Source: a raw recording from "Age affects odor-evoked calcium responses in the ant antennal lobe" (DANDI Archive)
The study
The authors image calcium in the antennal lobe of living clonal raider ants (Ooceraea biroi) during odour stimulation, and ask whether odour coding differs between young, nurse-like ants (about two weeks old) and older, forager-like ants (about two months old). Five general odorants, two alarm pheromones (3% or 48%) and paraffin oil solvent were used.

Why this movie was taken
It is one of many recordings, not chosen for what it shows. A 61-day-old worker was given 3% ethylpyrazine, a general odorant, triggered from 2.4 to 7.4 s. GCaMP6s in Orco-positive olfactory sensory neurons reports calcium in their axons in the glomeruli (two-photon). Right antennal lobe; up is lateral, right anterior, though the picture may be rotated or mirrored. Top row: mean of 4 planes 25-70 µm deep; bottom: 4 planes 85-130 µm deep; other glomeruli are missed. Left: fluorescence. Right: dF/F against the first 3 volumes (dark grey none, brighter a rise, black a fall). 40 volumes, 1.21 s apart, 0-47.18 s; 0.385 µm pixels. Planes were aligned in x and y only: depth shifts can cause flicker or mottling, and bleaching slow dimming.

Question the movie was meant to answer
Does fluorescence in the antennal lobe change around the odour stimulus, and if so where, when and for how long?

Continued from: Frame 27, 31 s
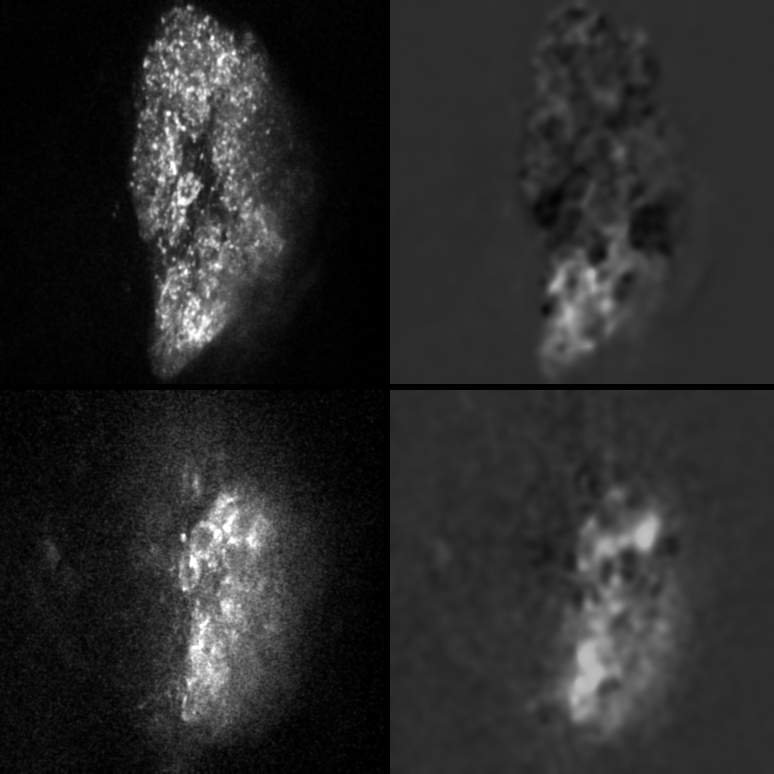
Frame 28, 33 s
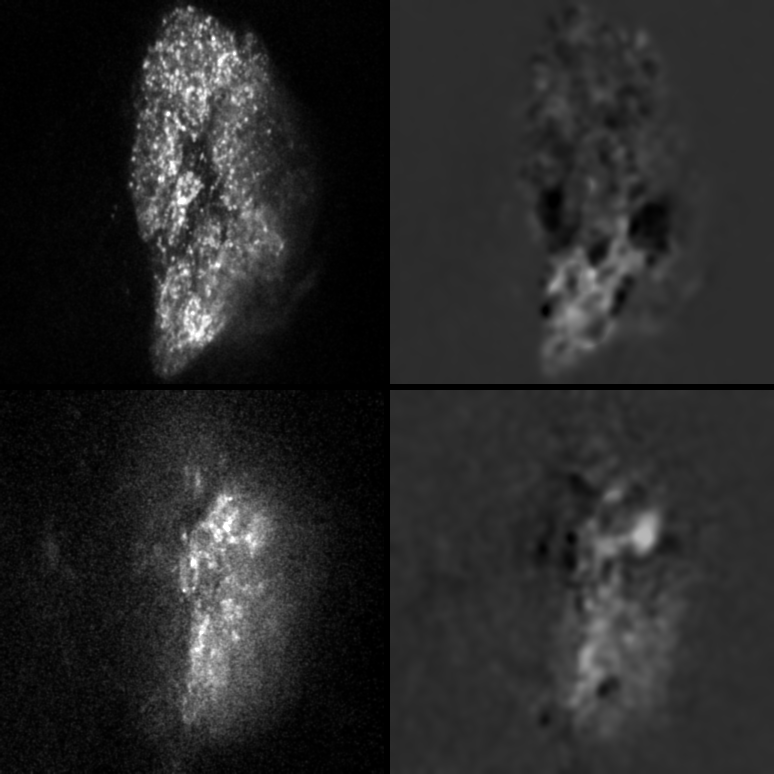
The sensory axons of the medial deep lobe lose about half of their extra signal within this single volume, from roughly 55% to 28% above baseline, while the persistent deep glomerulus keeps most of its own, still over 80% above baseline about 25 s after the odour trigger ended. The rounded dark spot near the medial end of the posterior band stands out again.

GCaMP6s can clear much of a transient in this time, so firing shared by these axons has probably dropped. The fine arrangement of the deep terminals hardly alters, as a return to the earlier depth would require. Small dark spots opening along the posterior edge and the dimming structure outside the lobe show that some refocusing goes with it.

In the shallow planes the medial axons remain about 25% above baseline, with sharper glomerular rims, so the two depths decay at different rates. The persistent glomerulus lost only a little as the band beside it fell by half, which points to a separate calcium signal beneath the shared one.

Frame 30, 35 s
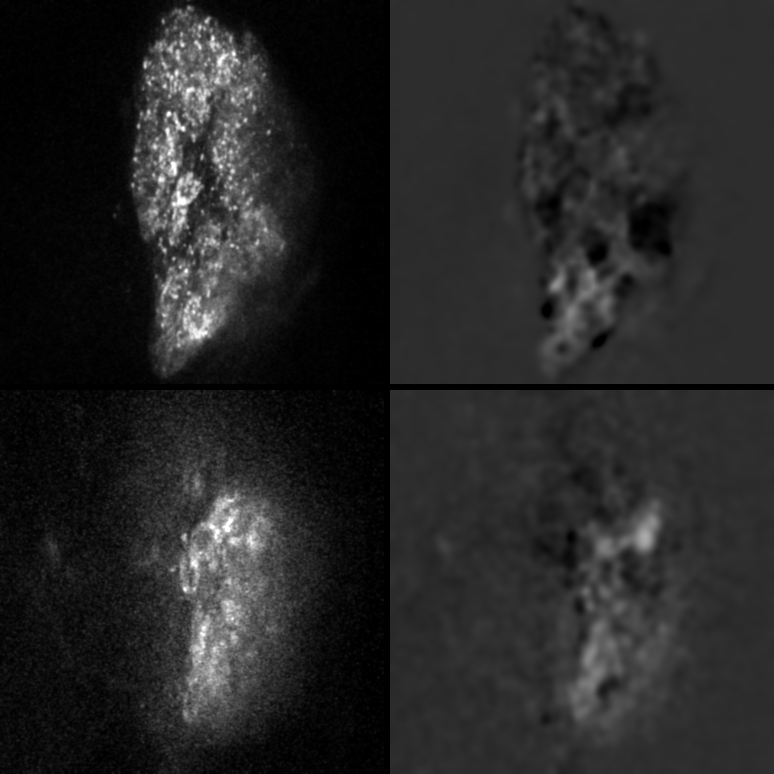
The sensory axons of the persistent deep glomerulus lose more of their extra signal, falling from over 80% to about 65% above baseline by 35 s, some 28 s after the odour trigger ended. Because the glomerulus had joined the shared rise, this loss is best read as that rise draining away, with its own longer signal remaining. The patch also stretches laterally, so a slightly different section may be sampled.

The shallow medial axons lose about half of the rise they kept at 33 s, from roughly 25% to 13% above baseline, most visibly around the medial tip. Small, sharp dark spots deepen along both edges, including a new one on the anterior side by 35 s, which suggests some terminals leaving focus. Most terminals keep their arrangement, however, so a shared calcium transient ending probably accounts for much of the loss. The deep posterior band remains modestly raised near its medial end, so activity has not returned uniformly to baseline.

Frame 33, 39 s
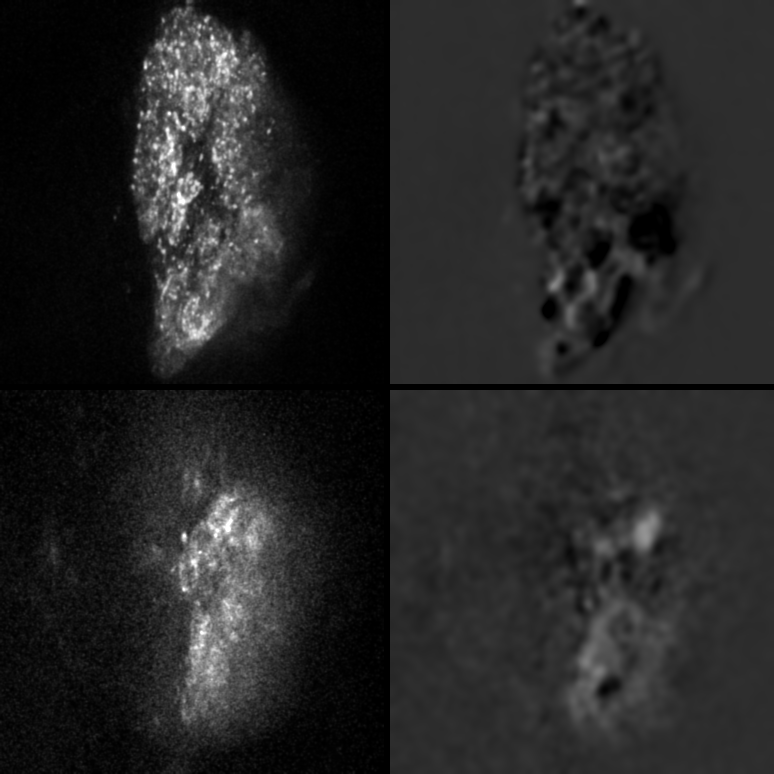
The sensory axons of the medial shallow lobe lose the rest of their shared rise and are back at baseline by 39 s, but not smoothly. The dark spot on the anterior side of the medial tip vanishes at 36 s as nearby terminals brighten, and darkening is back by 38 s as a strip that runs along that edge by 39 s. The medial cluster again becomes a ring around a dimmer core, and the faint process outside the lobe reappears, much as at 10 s. The shallow tissue has therefore probably moved back towards that depth, so movement contributes to the loss here as well as fading calcium. The deep posterior band stays almost 20% above baseline in its new arrangement.

The persistent deep glomerulus stays compact and raised, a little over 50% above baseline about 31 s after the odour trigger ended. That is the level it held before the medial axons brightened. It has shed only the shared part of its rise, so its receptors are probably still driven, as in the sustained response that began near the end of the stimulus.

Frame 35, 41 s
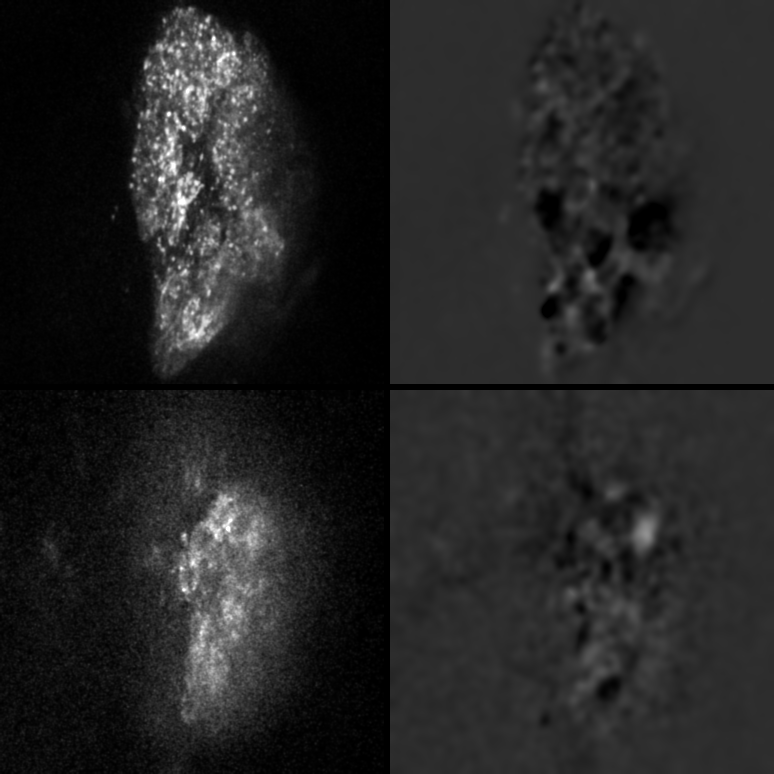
The sensory axons of the medial deep lobe lose their remaining extra signal, while the persistent deep glomerulus keeps its own, around 50% above baseline about 34 s after the odour trigger ended. The broad rise still visible at 39 s thins at 40 s and is patchy and within a few per cent of baseline by 41 s. As the tail of the shared rise that peaked at 28-30 s, it is too slow for GCaMP6s clearance alone, so firing probably tapered off, with some settling of the tissue. New dark spots along the posterior edge favour a little movement.

In the shallow planes, the anterior dark patch breaks up at 40 s and re-forms by 41 s, and a posterior spot deepens as the strip along the medial tip weakens. Such quick, opposite changes at the edges fit small depth shifts better than inhibition.

The glomerulus has now outlasted both the rise and the fall of its neighbours without a comparable loss. A constant focus offset would be an odd coincidence through so much movement, so lasting calcium entry is the better explanation.

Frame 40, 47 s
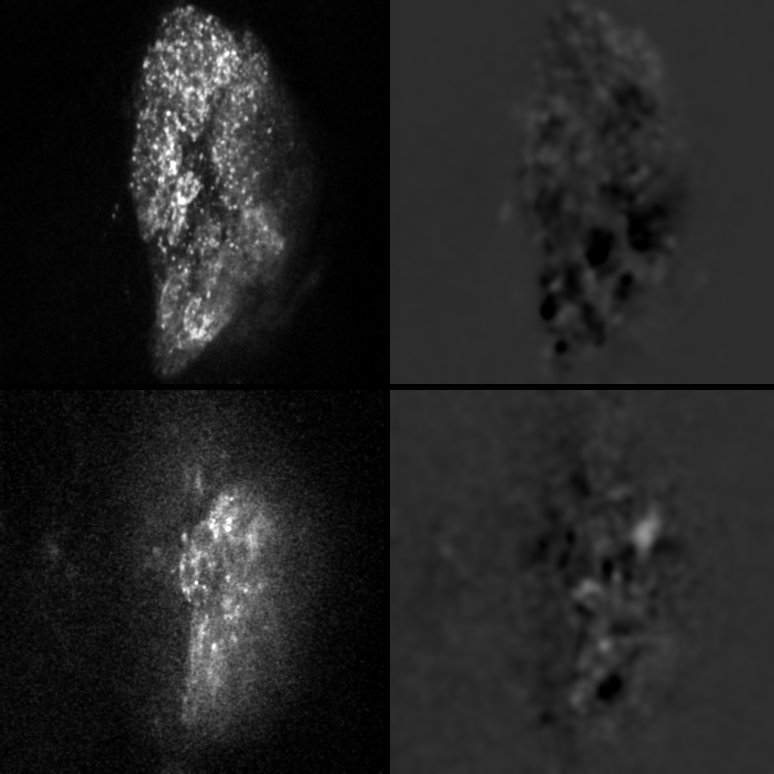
The recording ends with the sensory axons of the persistent deep glomerulus still about 50% above baseline, almost 40 s after the odour trigger ended, with at most a slow decline from their 60-65% plateau. Their receptors must still be firing, either on lingering ethylpyrazine or because they are slow to shut off. A lasting focus offset is unlikely, because the same glomerulus stays raised in this ant's second ethylpyrazine trial and does not rise with 4-methyl-3-heptanol. In another 61-day-old ant, a glomerulus in a similar place rises as late and then falls to about 20% above baseline by the end, so the response can decay.

The tissue around it still shifts. In the shallow lobe, a posterior dark patch fills in from 45 s, a recovery that bleaching cannot explain, while the anterior and central ones remain and the small medial rises fade. A small posterior patch of deep axons has stayed weakly raised since 44 s, and deep terminals look more punctate by 47 s, probably from refocusing.

One glomerulus therefore answers ethylpyrazine in these planes, late and for the rest of the recording. Others may have been missed or hidden by movement.

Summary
Olfactory sensory neurons in the ant's antenna use odour receptors paired with Orco. Odour-evoked spikes carry calcium into their axon terminals in the glomeruli, where GCaMP6s reports it and transmitter passes the signal to the next neurons. At 0 s the terminals showed only resting fluorescence. During the trigger (2.4-7.4 s), two medial shallow patches brightened at 4 s as the lobe shifted in depth, and were back near baseline by 6 s. One deep glomerulus at the lateral, probably anterior side then rose by 14% at 8 s and 39% at 10 s, reached 60-65% by 16-18 s and was still about 50% up at 47 s. From 27 s the medial axons at both depths brightened together, peaking at 28-30 s. The shallow rise was gone by 39 s and the deep one by 41 s. Terminals changed arrangement when this rise began, so the tissue moved, but deep terminals largely kept their new arrangement as the brightness faded, which favours shared calcium as well.

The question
Yes: fluorescence changes in one glomerulus in a way best explained by ethylpyrazine. It is at baseline until 7 s, starts to rise about 6 s after the trigger, and stays up for the remaining 39 s. The same glomerulus rises with the same delay and lasts in a second ethylpyrazine trial of this ant, but not with 4-methyl-3-heptanol. In another 61-day-old ant given ethylpyrazine, a glomerulus in a similar place rises equally late and declines slowly; a third such ant shows no clear response. The fixed delay suggests slow odour delivery, so timing is relative to the trigger, not to arrival at the antenna. The medial rise starts about 19 s after the trigger ends and at a different time (about 33 s into the recording) in the second trial, so it is not locked to the odour. Weak responses could be hidden by movement or unsampled.

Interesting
1. The deep glomerulus stays active for nearly 40 s. Ethylpyrazine may linger, or its receptor may be slow to shut off: in Drosophila, some odorants leave particular receptors firing for minutes after a brief pulse, and a class of pyrazines was reported to act similarly [PMC4735300]. Confidence that this is calcium is high; the cause of the persistence is open. Measuring odour clearance at the antenna, and testing whether other glomeruli that respond to the same vapour also persist, would separate these.

2. The medial axons brighten together from 27 s while the lateral shallow lobe barely changes. A similar rise comes later in this ant's second ethylpyrazine trial, and a weaker one late in its 4-methyl-3-heptanol trial. Shared activity accompanying the ant's own movement is my guess, with moderate confidence that calcium contributes. A calcium-insensitive red marker and video of the ant would test this.

3. Some shallow glomeruli show a ring of terminals around a dimmer core (0, 10 s). In honeybees, sensory axons mainly supply the glomerular rim, so similar layering is possible; confidence is moderate, since the ring's clarity varies with depth. Fixed-tissue reconstruction with synaptic and projection-neuron labels would test it.

